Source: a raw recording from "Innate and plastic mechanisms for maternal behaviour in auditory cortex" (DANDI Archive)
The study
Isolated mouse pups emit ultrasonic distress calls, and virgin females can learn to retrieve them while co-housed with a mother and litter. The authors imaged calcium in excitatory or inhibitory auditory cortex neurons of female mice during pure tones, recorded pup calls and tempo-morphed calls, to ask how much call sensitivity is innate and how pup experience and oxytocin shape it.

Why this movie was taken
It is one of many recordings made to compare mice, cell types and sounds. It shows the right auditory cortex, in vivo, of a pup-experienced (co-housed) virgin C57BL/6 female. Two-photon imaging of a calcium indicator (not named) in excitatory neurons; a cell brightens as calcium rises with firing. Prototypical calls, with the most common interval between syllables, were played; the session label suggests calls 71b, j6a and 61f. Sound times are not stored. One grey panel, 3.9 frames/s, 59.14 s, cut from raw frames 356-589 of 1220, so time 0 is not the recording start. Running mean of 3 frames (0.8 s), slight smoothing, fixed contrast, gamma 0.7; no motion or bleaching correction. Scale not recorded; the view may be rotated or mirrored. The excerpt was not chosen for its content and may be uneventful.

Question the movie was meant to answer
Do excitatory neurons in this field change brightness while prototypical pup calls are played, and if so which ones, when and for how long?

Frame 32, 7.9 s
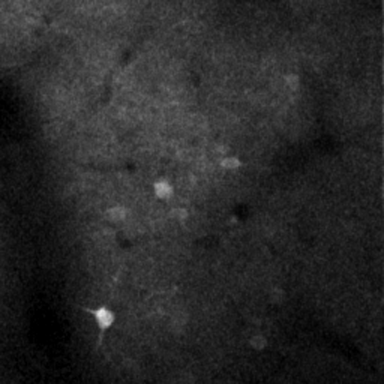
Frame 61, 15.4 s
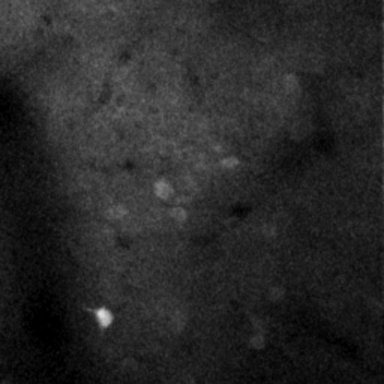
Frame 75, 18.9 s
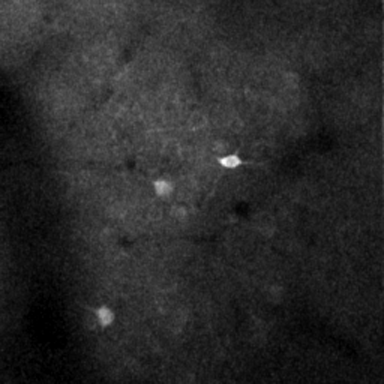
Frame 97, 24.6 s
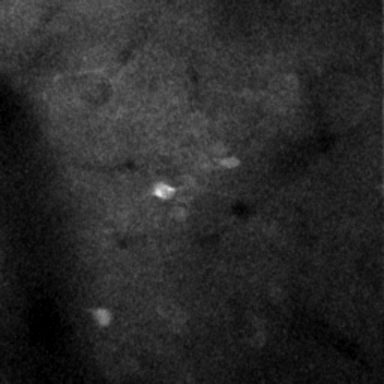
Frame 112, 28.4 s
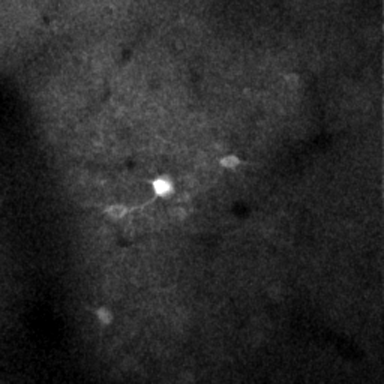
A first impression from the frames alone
Bursts start as a bright ring around a dark nucleus, then the nuclear region fills in while the cell is still bright. Seen in frames: the upper-right neuron is a clear ring at 6.7, 18.4, 28.4-28.7 and 35.3 s, but a filled spindle about 1-3 s later (8.4, 20.2-21.8, 30.2, 37.1 s). The left neuron goes from ring (28.4-28.7 s) to filled blur (30.2 s). The oval central neuron shows a rim at 24.6-25.3 s and again near 44.5 s before filling. The notes explain the lost ring in the left cell by dimming cytoplasm, but the upper-right cell is still bright when filled at 21.8 s. Established knowledge: cytoplasmic calcium can enter the nucleus with a delay and decay there more slowly, and some indicator can leak into nuclei. Inference: these may be delayed nuclear calcium signals after each burst, the type of signal that couples firing to transcription, which would be relevant to pup-experience plasticity. Alternatives are a small depth shift, out-of-focus light from above and below the nucleus, or display saturation near 20 s.

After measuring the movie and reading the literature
One neuron's centre brightens after its rim
In one mouse auditory cortex neuron, activity often shows first as a bright ring and the dark middle, probably the nucleus, fills in shortly afterwards; weaker signs of a late centre appear in other cells, but those could come from cell shape, and nothing links the effect to pup calls.

If a calcium sensor sits partly in the nucleus, and nuclear calcium follows cytoplasmic calcium late, an active neuron should appear first as a ring and then fill in. The first reader saw this. It holds in one cell, in three of four claimed bursts.

The upper-right neuron is a ring at frames 27-30 and filled by 33; a ring at 72-75 and filled by 78-88 while still bright; a weak ring at 138-141, filled by 147. At 110-113 it is nearly filled from the start. A nucleus still loaded by earlier activity could explain that exception, but this was not tested.

Thin edges of a cell can be faster than its thick body, so a late centre need not be nuclear. Lag maps do show early edges and dendrite stubs. The thick left end of the soma is the best control available: the nuclear region is later than it in six of six time blocks (+0.067 against -0.009 s overall), without saturated frames. Three results weaken this. The right end is as late as or later than the nucleus in three of six blocks. The left end itself lags the upper and lower edges in most events. No interval was computed for nucleus minus left end. The nucleus/ring ratio also wanders outside bursts and correlates only -0.31 with relative rate of rise. I put a real nuclear lag in this cell at about 65%.

In-plane shift does not track the ratio and the core-rim lag survives shift regression; axial motion could not be measured. Time averaging acts equally on all pixels, but the lag is a quarter of a frame interval.

The left neuron shows ring then blur once, with an interval touching zero. The central 'ring' is unsafe because two cells seem to overlap.

Across five movies from three mice, the core is later than the rim in 44 of 59 cells; 16 intervals lie above zero, none below, and 43 include zero. Of four other movies, two are significant and two are not. The cap control was not run in those cells, so this is a core-rim tendency only. It is present in a naive mouse, so nothing ties it to pup experience.

Calcium entry into neuronal nuclei is known; the nearest paper opened found no delay at the envelope (PMC1950097). GCaMP leak into nuclei is also known (PMC9699699). The sensor is unrecorded and the source paper could not be read. Mechanism, transcription and plasticity are untested. This is a modest, mostly expected effect.

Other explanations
1) Geometry: thin edges and dendrites faster than thick soma. About 20% for the upper-right cell, and at least as likely as a nuclear lag for the population. For: early edges and dendrite stubs in lag maps (edge lag to -0.29 s), left cap later than edges, upper edge -0.131 s. Against: nucleus later than left cap, 6 of 6 blocks. 
2) Depth or lateral shift: 5%. Ratio against in-plane shifts r = -0.24 and 0.01; lag survives shift regression. Axial motion unmeasured. 
3) Saturation: 3%. Present at frames 75-82; lags remain without those frames and other bursts do not saturate at this cell. 
4) Out-of-focus cytoplasm: 4% as full cause; it would add a prompt signal and should not lag. 
5) Overlapping cell or noise: 3% for the upper-right cell; overlap likely in the central pair.

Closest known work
Nearest: PMC1950097 (opened), Eder & Bading, hippocampal neurons, Fluo-4 with calcium uncaging. Same: cytosolic calcium rises are followed by nuclear rises. Differs: no measurable delay at the envelope at 2.5 or 11.6 Hz, which speaks against a simple envelope barrier as the source of the lag here; chemical dye, uncaging rather than spontaneous or sound-driven activity in vivo. 
PMC5904127 (opened): cytosolic and nuclear calcium in the same cultured neuron with targeted GCaMP-X; also nuclear accumulation of GCaMP. Differs: targeted sensors, potassium stimulation. 
PMC9699699 (opened): nucleus-excluded and nucleus-filled GCaMP cortical neurons in vivo. Differs: filling develops over weeks, not within seconds. 
PMC10368568 (opened): nuclear calcium closely coupled to cytosolic transients. 
PMC2262942 (opened) and PMC4123881 (opened): nothing on a nuclear lag in the passages returned. 
PMC2718706 (not opened): nuclear calcium and gene expression. 
Left as new: only that an archived, untargeted in vivo cortical recording shows a ring-to-fill sequence within bursts of one cell. The search was limited and may have missed in vivo reports.

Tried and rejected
First crop missed the cell. Lag maps: of 30 sites in three movies, 27 could be scored; core later than edge in 20, equal in 1, earlier in 6; some sites are dendrites rather than somata, and edge effects mean core-rim lag alone is no proof. First population script failed. In the rerun, fall/rise core:rim ratio is 1.20 for the upper-right cell, but the movie medians are only 1.08, 1.04 and 1.02 in three movies and undefined in two, with impossible values in some weak cells; the bootstrap is rough, with one estimate (121, 91) lying outside its own interval. 
Processing: the centred 3- or 5-frame mean acts alike on all pixels and should not create a lag between regions, but it blurs onsets, and 0.067 s is about a quarter of one frame interval. Smoothing and enlargement mix nucleus with cytoplasm and would dilute a difference. Fixed contrast and gamma were inverted from 8-bit values; clipping hit frames 75-82. The excerpt is 232 frames of a 1220-frame recording, so few bursts are seen. Single plane, so no projection. Searches ran out.

